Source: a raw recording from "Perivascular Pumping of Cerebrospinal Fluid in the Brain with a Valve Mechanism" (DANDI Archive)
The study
Penetrating branches of the middle cerebral artery were imaged by two-photon microscopy in living mice, at 0 and 100 µm depth, with air puffs to the whiskers to study functional hyperemia (the blood-flow response to neural activity). The authors ask how arterial wall motion could pump cerebrospinal fluid along the spaces around these vessels.

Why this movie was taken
It is one of many such recordings, from several mice and both depths; nobody chose it for what it shows, and it may be uneventful. Male C57BL/6JRj mouse 307, 99 days old, recording 1, upper plane (0 µm), cerebral cortex. One grayscale panel: FITC dye in the blood (910 nm excitation) makes vessel lumens bright, so their width reports vessel diameter; the vessel wall and cerebrospinal fluid are not labelled. The round profile near the centre is the penetrating artery in cross-section; the other vessels are not identified. Baseline 0 to 30 s, air puffs 30 to 60 s (protocol timing), no stimulus 60 to 97 s. There are 175 frames, each averaging 33 raw frames (about 0.6 s), so heartbeat pulsation is not resolved. Contrast is fixed; motion and bleaching are uncorrected; comb-like edges are a scan artefact. No scale is recorded, and the picture may be rotated or mirrored.

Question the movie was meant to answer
Does the diameter of the penetrating artery change around whisker stimulation and, if so, when and how?

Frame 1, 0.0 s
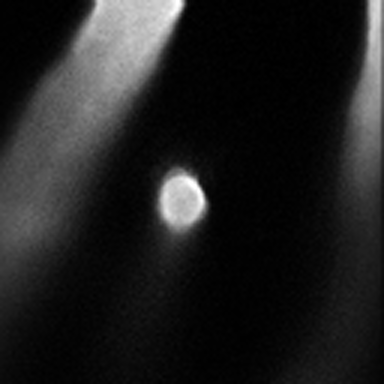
The penetrating artery is a branch of the middle cerebral artery that turns down from the brain surface to supply a column of cortex. Circular smooth muscle sets its calibre: calcium entry and myosin activity hold the muscle partly contracted, while pressure pushes outward. From other work, active neurons, with contributions from interneurons, astrocytes and endothelium, release or relay dilating signals such as nitric oxide, prostaglandins and potassium, so the muscle relaxes and flow rises, typically within a second or two. The whisker puffs will test that response; wall movement could also displace fluid in the unlabelled perivascular space.

At the start of baseline the artery is open and perfused, with a slightly oval, sharply bounded lumen. Its rim is brighter than its core, probably because red cells, which exclude the dye, crowd the centre and leave a plasma-rich layer along the wall. The dark surroundings show no obvious dye leakage, consistent with an intact blood–brain barrier. A faint streak beside the artery may be a connecting segment outside the focal plane. Two larger neighbouring vessels also carry dye and fade as they leave that plane; their identity is unknown. A single frame gives a reference calibre, but cannot reveal muscle tone or spontaneous vasomotion.

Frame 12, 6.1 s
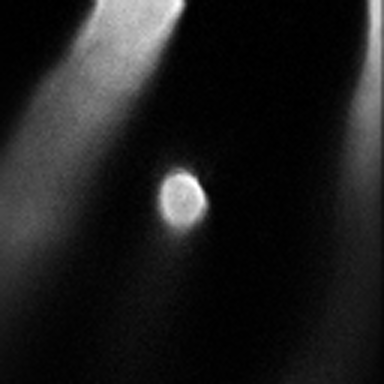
The penetrating artery holds its calibre through these first seconds of baseline. Its lumen keeps the same width and slightly oval outline, with no steady widening or narrowing, so contraction of the wall muscle and blood pressure are probably close to balance. Spontaneous vasomotion in cortical arterioles is known from other work to cycle over roughly ten seconds, so six quiet seconds cannot exclude it, and small changes could lie below what can be resolved here.

The main change is probably a small shift of the cortex in depth. From about 3 s both neighbouring vessels dim by roughly a tenth along the stretches where they leave the focal plane, and they stay dimmer. At the same time the dim cap on one side of the artery becomes slightly thinner as the bright profile extends a little toward it. The artery probably bends or tilts there, so a different part of the lumen comes into focus; this is not good evidence of dilation. Brighter patches also come and go inside the larger neighbouring vessel, probably reflecting uneven mixing of red cells and plasma in moving blood.

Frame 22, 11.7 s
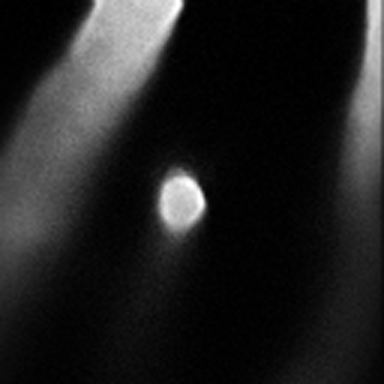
The penetrating artery still holds its calibre at rest: its lumen keeps nearly the same width, and the opposite walls show no clear sustained movement toward or away from each other. Nearly twelve seconds of baseline now make a large, slow vasomotion cycle less likely here, though a small one could still be hidden.

What changes is probably the tissue's position. The sharp lumen slides away from its dim cap, which thickens again, while both neighbouring vessels stay brighter further along their lengths and the faint streak beside the artery strengthens slightly. The shift appears partly at 8.9 s, eases, then returns more strongly by 11.7 s. Vessels that change together like this suggest that the cortex moved slightly in depth, perhaps with breathing or a small body movement; independent changes in wall tone would not readily explain it. The cap's reversal supports the earlier reading that the artery bends or tilts here, so width at one level must be interpreted cautiously.

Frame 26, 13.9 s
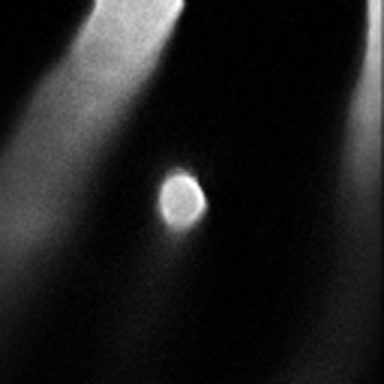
The penetrating artery remains at its resting calibre: the opposite walls of its sharp lumen stay about the same distance apart, so the balance between muscle tone and pressure shows no visible change. The small point on one side of the rim also persists, which fits a fixed bend or the beginning of a branch better than local contraction, though one plane cannot tell which.

The cortex probably drifts part of the way back in depth. The larger neighbouring vessel dims along its sloping length, while the artery's cap becomes marginally thinner, but the change wavers rather than running smoothly in one direction. Breathing remains possible; however, mice usually breathe more than once within each averaged frame, so slower body or tissue movement may contribute as well. Fourteen seconds of baseline therefore show position shifting more than vessel tone, and a later response should appear as both walls moving apart, beyond this wavering.

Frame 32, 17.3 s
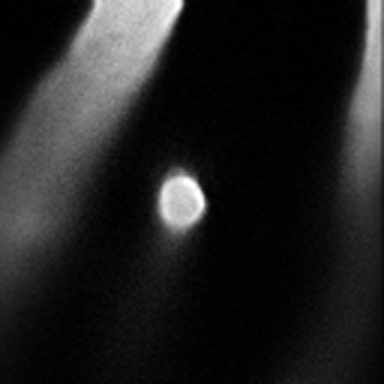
The penetrating artery keeps its resting calibre. Its opposite walls stay about the same distance apart, so muscle tone still shows no visible change after seventeen seconds without stimulation. This makes a large spontaneous vasomotion cycle less likely still, though a small one could be hidden.

The cortex instead probably shifts in depth again, in the same direction as at 11.7 s and mostly near the end of this interval. The sharp lumen slides slightly away from its dim cap, which thickens, while the larger neighbouring vessel brightens further along its slope. The point on the artery's rim becomes a little blunter at the same time, as expected if the plane now cuts a different level of a bend or branch origin. The return of this pattern suggests that the tissue moves back and forth rather than drifting steadily; slow body movement or a change in brain volume could cause it, but neither is measured here.

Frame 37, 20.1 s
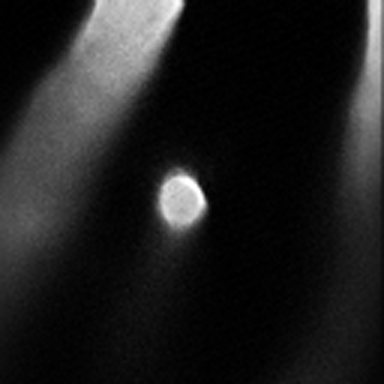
The penetrating artery still holds its resting calibre at twenty seconds. Its opposite walls remain about equally far apart, so the wall muscle shows no visible relaxation or constriction, and there is still no sign of a large vasomotion cycle before the puffs begin.

The cortex probably moves back and forth in depth without settling. The larger neighbouring vessel dims along its slope by 17.8 s, brightens fully again at 19.0 to 19.5 s, then dims by 20.1 s, when the artery's cap is also slightly thinner and the point on its rim sharper. Because the point sharpens while the lumen keeps its width, this again fits a different level of a bend or branch origin better than local muscle action. The second shift follows the one at 17.3 s by only about two seconds, so breathing could contribute if its cycles do not average out evenly within each frame, though breathing is not recorded here.

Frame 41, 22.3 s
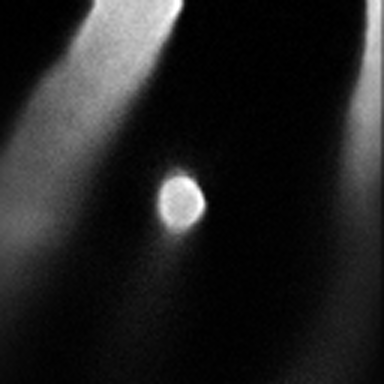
The penetrating artery keeps its resting calibre through 22 seconds. Its opposite walls stay almost the same distance apart, so the muscle shows no visible relaxation or constriction beyond the small wavering already seen.

The cortex probably shifts in depth once more, in the direction noted at 11.7, 17.3 and 19.5 s. Little changes until about 21.2 s; then, over roughly one second, the larger neighbouring vessel brightens further along its slope, the streak beside the artery strengthens slightly, and the artery's sharp lumen slides a little away from its cap while the point on its rim becomes blunter. The lumen also reaches slightly further toward the streak, as expected of a tilted vessel cut at another level, so this is weak evidence of dilation.

The last three shifts are only two to three seconds apart, slower than individual breaths in most mice. Breathing sampled unevenly by the averaged frames could still produce such a slow pattern, but the spacing is too irregular and the returns too few to establish a rhythm.

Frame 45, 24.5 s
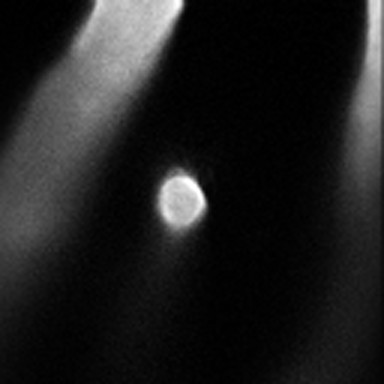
The penetrating artery still holds its resting calibre at 24.5 s. Its opposite walls keep about the same separation, so the muscle shows no visible relaxation or constriction with about five seconds of baseline left.

The cortex probably returns most of the way in depth, largely within the first half second or so. The larger neighbouring vessel dims along its slope by 22.9 s, changes little until 24.0 s and dims slightly more by 24.5 s. Meanwhile the point on the artery's rim sharpens, the lumen retreats a little from the faint streak and its opposite end moves back toward the cap. Both ends therefore move the same way, reversing the change seen by 22.3 s without altering the lumen's width, which again favours a tilted or branching vessel cut at another level over local muscle action.

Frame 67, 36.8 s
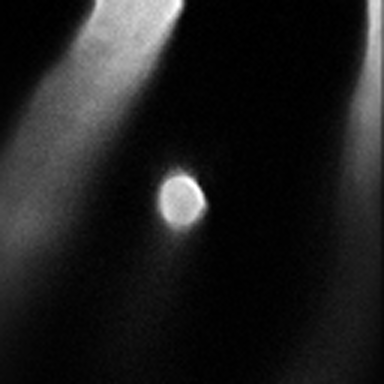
The penetrating artery shows no dilation in the first seven seconds of the scheduled whisker puffs. Its lumen, averaged over all directions, stays about 1% narrower than earlier in baseline, a slight step already present near 28 s, before the puffs, and it does not widen after they start. Any relaxation of the wall muscle is therefore too small to separate from the wavering. At 36.8 s the lumen reaches marginally further on the pointed side, but the opposite wall stays put and the point itself is sharper, which fits a slightly different level of the bend or branch origin better than widening all round.

In awake mice, penetrating arterioles reached their first peak within five seconds of whisker puffs and widened further when puffs lasted 30 s [PMC9780254]. A prompt response of that kind is missing here. Possible reasons include a vessel outside the activated whisker area, weak drive, or reactivity dampened by anaesthesia or brain state; none is measured. Later dilation remains possible.

The cortex also makes brief depth shifts near 25.1, 31.8, 34.6 and 36.2 s, each showing as both neighbouring vessels brightening for a frame, before as well as during the puffs.

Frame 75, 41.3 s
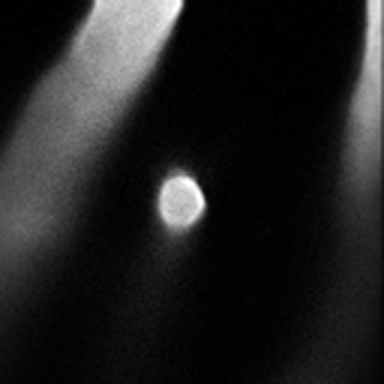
The penetrating artery still shows no dilation eleven seconds into the scheduled puffs. Its opposite walls keep about the same separation through 41.3 s, and its mean diameter stays just over 1% below the early baseline, so any relaxation of the wall muscle remains within the wavering. The early phase of functional hyperemia has passed without a visible response; a late phase during continued stimulation remains possible.

The cortex probably shifts in depth twice, briefly near 37.9 s and again at 41.3 s, in the direction seen at 11.7, 17.3 and 22.3 s. At 41.3 s the sharp lumen slides slightly away from its cap, the point on its rim becomes blunter, and both neighbouring vessels brighten further along their slopes. The lumen's two ends move the same way rather than apart, which fits displacement of a tilted vessel, not widening. Because the same shift occurred before stimulation, it need not be a reaction to the puffs, though a small puff-evoked body movement cannot be excluded.

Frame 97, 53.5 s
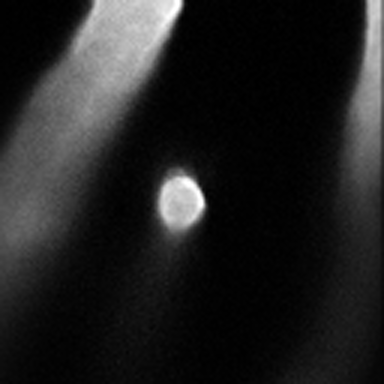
The penetrating artery may relax very slightly late in the scheduled puffs. From about 46 s its cross-section enlarges by roughly 3%, about 1% in mean diameter, and stays so near 50 to 53.5 s. The gain lies along the lumen's long and oblique axes, while the width across the pointed side does not increase. In awake mice, 30 s of whisker stimulation evokes a second, late phase of arteriole dilation, dependent on astrocyte calcium [PMC9780254]; a weak late phase would fit this timing. The lumen here only regains its early baseline size, so the response is small at most.

A depth shift of the cortex could account for most of it. From about 46 s both neighbouring vessels become roughly a tenth brighter along their slopes and, unlike the earlier one-frame shifts, stay brighter, while the lumen's end toward the streak extends by a similar step. The same shift made the lumen look 1 to 2% larger during baseline. Dilation and displacement therefore cannot be cleanly separated. The lasting shift begins well after puff onset, and a puff-evoked body movement or swelling of the cortex could contribute, though neither is measured.

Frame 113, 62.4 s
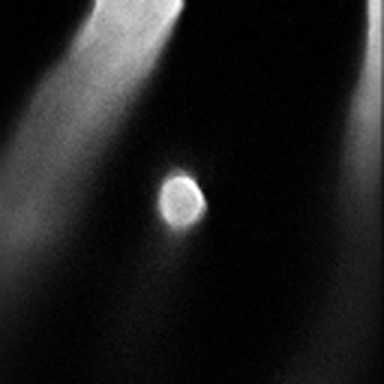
The penetrating artery narrows slightly as the scheduled puffs end. Between about 54 and 60 s its cross-section shrinks by roughly 4%, about 2% in mean diameter, taking it just below its baseline size. The wall on the pointed side and the neighbouring wall near the cap move inward. Both neighbouring vessels stay bright along their slopes through most of this time, so the depth shift behind the earlier enlargement has not yet reversed and does not readily explain the narrowing. Returning muscle tone is a reasonable guess: it could be the end of a weak late dilation, or the start of a constriction. The change begins before the scheduled puff offset, so it is not simply a reaction to the puffs stopping.

The cortex then probably moves back in depth. From 61.3 to 62.4 s, within about two seconds of the scheduled puff offset, the neighbouring vessels lose the extra brightness they held since about 46 s, the lumen's end toward the streak retreats, and the point on the rim reaches marginally outward. The lasting shift thus spans the second half of the puffs; a link to stimulation is possible, but similar shorter shifts occurred during baseline.

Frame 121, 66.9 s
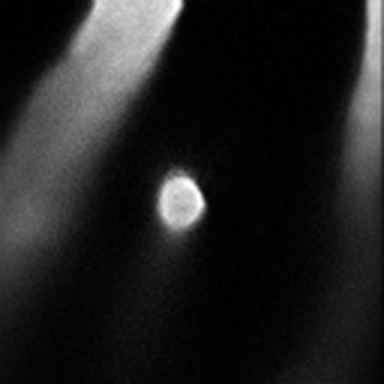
The penetrating artery stays slightly narrow through the first seven seconds after the scheduled puffs. Its mean diameter holds about 2% below the early baseline, with no rebound toward it and no further step. In other work, arterioles can dip below resting calibre after a dilation; an undershoot is one reading here, but with so little dilation before it, a slow rise in muscle tone unrelated to the puffs is equally possible.

The cortex probably shifts in depth again, in the direction seen at 41.3 s. The larger neighbouring vessel brightens further along its slope by 64.1 s, wavers, then brightens again by 66.9 s, while the artery's cap separates a little more from the sharp lumen, whose opposite end reaches slightly toward the streak. That small lengthening without widening favours a tilted vessel cut at another level, not relaxation of the wall.

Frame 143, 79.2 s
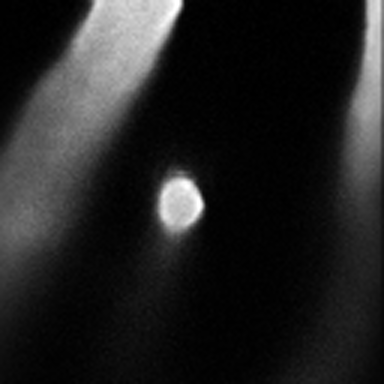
The penetrating artery continues to narrow slowly to about 19 s after the scheduled puffs. The distance from the pointed wall to the opposite wall falls by a further 2 to 3% in this interval, to roughly 5% below early baseline, while mean diameter over all directions is down by about 2 to 3%. The pointed wall does nearly all the moving. A gradual rise in smooth muscle tone would narrow the lumen at about this pace, but muscle normally acts round the whole circumference, so the one-sided change also leaves room for slow displacement of a tilted or branching segment.

The cortex probably shifts in depth for a frame or so near 74.7, 77.5 and 79.2 s, in the direction seen at 66.9 s. At these moments both neighbouring vessels brighten along their slopes, the faint streak beside the artery strengthens, and the lumen slides toward the streak and away from its cap. The narrowing across the pointed side persists between these shifts, so they do not by themselves explain it.

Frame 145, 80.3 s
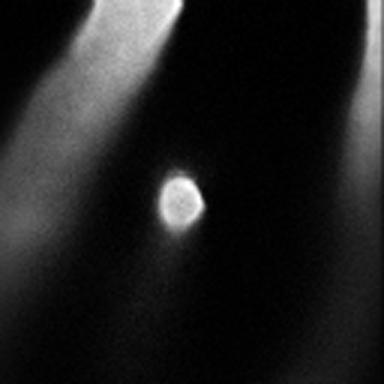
The penetrating artery keeps the slightly narrowed calibre it had reached. The distance across its pointed side does not change over this second, so the wall muscle shows no separate relaxation or constriction.

The cortex probably moves back in depth, reversing the brief shift at 79.2 s. The larger neighbouring vessel dims along its slope at 79.7 s and again by 80.3 s, while the artery's lumen retreats slightly at the end facing the faint streak, its cap becomes marginally fainter and the point on its rim sharpens a little. The lumen shortens at that end without narrowing across the pointed side, which fits a tilted or branching vessel cut at another level better than constriction. The reversal takes about a second, as the shift itself did, so a breath or small body movement could contribute, though neither is recorded.

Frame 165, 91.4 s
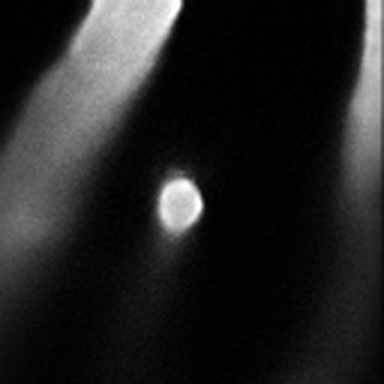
The penetrating artery narrows a little more and then stays narrow to about 31 s after the scheduled puffs. By about 84 s its mean diameter is some 4% below early baseline and its cross-section about 7 to 8% smaller, after which it levels off. At 84 s the neighbouring vessels are about as bright as in baseline, so tissue depth, as far as they report it, is similar while the lumen is smaller. That favours a slow, modest constriction of the wall muscle over a simple change of level, although the pointed side and the wall near the cap still move inward more than the rest, and a sideways tilt of the segment cannot be excluded.

The cortex probably then shifts in depth, in the direction seen at 79.2 s. The smaller neighbouring vessel at the edge of the field is dimmest near 84.2 s, then brightens along its slope, with much wavering, and most strongly in the last second before 91.4 s; the larger one also brightens. The artery's lumen slides toward the faint streak and away from its cap. Gradual tissue movement or a small change in brain volume could do this; neither is measured.

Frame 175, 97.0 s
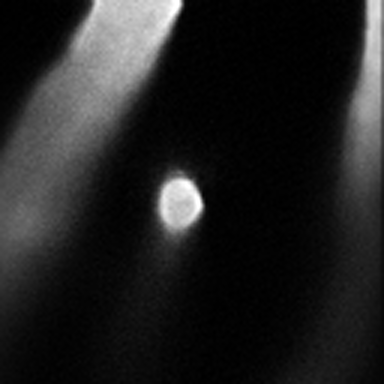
The penetrating artery ends the recording slightly narrowed. At 97.0 s the distance across its pointed side is about 7% below early baseline and its mean diameter about 4% below, with no recovery toward the starting size. The cortex probably moves part of the way back in depth, opposite to the shift seen soon after 91.4 s: both neighbouring vessels dim slightly along their slopes and the point on the rim sharpens, while the width across that side stays reduced.

Over the whole recording the artery shows no prompt dilation to the scheduled puffs. Its cross-section enlarges by about 3% near 46 to 54 s, largely together with a depth shift, then shrinks from about 54 s to below baseline. Functional hyperemia was therefore weak at this level, or confined to a small late phase. Slow constriction probably explains much of the later narrowing, since it remains when the neighbouring vessels look as they did in baseline, but the one-sided wall movement keeps a tilt of the segment in play. A smaller lumen would leave more room for cerebrospinal fluid around the vessel, though the fluid is unlabelled and heartbeat-driven wall motion is averaged out. Weak neural drive, a vessel outside the activated whisker area and poor reactivity remain possible explanations.

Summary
The penetrating artery carries blood from the brain surface into the cortex, and the tone of its wall muscle sets its calibre. Here it stays open and perfused. It holds its calibre to within about 1% in mean diameter through baseline and does not dilate in the first 15 s of the scheduled puffs (30 to 60 s). Its cross-section then enlarges by about 3% near 46 to 54 s, shrinks from about 54 s, and falls slowly to 7 or 8% below baseline by about 84 s, where it stays until 97 s.

The cortex probably shifts repeatedly in depth. Short shifts, often two to three seconds apart, occur before, during and after the puffs (for example 17.3, 19.5, 22.3, 41.3 and 79.2 s), and longer ones last from about 46 to 61 s and from about 91 s. Neighbouring vessels brighten along their slopes while the artery's lumen slides away from its dim cap.

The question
The artery's diameter changes, but only slightly, and not promptly with the puffs. In awake mice, penetrating arterioles peak within five seconds of whisker puffs and dilate further, in a second phase, when stimulation lasts 30 s [PMC9780254]. Four of five other recordings from this study show cross-sections growing by roughly a tenth to a third within several seconds of puff onset, including a deeper recording from the same mouse, whose baseline wandered; several grow again near 50 to 55 s. This artery lacks the first response. Its enlargement near 50 to 54 s, about 1% in mean diameter, falls in the same window, but most of it coincides with a depth shift, so a weak late dilation is possible and not proven.

The later narrowing, about 4% in mean diameter and 7% across the pointed side, is larger than the baseline wavering. It remains when frames with equally bright neighbouring vessels are compared, which favours slow constriction. Because the pointed wall moves most, a tilt of the segment cannot be excluded. Brief responses and heartbeat pulsation remain unresolved, and puff delivery and neural activity are not shown.

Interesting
1. The artery ends narrower than it began, starting near 54 s, before the scheduled puff offset. This could be slow constriction from rising arousal, falling carbon dioxide or pressure, an undershoot after a weak dilation, or displacement of a bent segment. I am sure of the narrowing, moderately confident of constriction, unsure of its cause. Motion-corrected diameters along several axes, from fast image stacks with a labelled wall, would separate these.

2. The point on the artery's rim persists, sharpening and blunting as the tissue shifts. It probably marks a bend or branch origin, where muscle arrangement and flow may differ; confidence is moderate. A depth stack with smooth-muscle labelling would show the anatomy, and repeated stimulation would test whether that side reacts differently.

3. One lasting depth shift begins midway through the puffs and reverses within about two seconds of their scheduled end. Body movement or a change in cortical volume could produce it; one occurrence cannot establish a link. In awake mice, tissue beside arterioles is displaced as they dilate [PMC7441569], so tissue motion and perivascular fluid may be coupled, though any effect on fluid here is a guess. Recording breathing and body movement while imaging fluid tracer and tissue landmarks would test this.

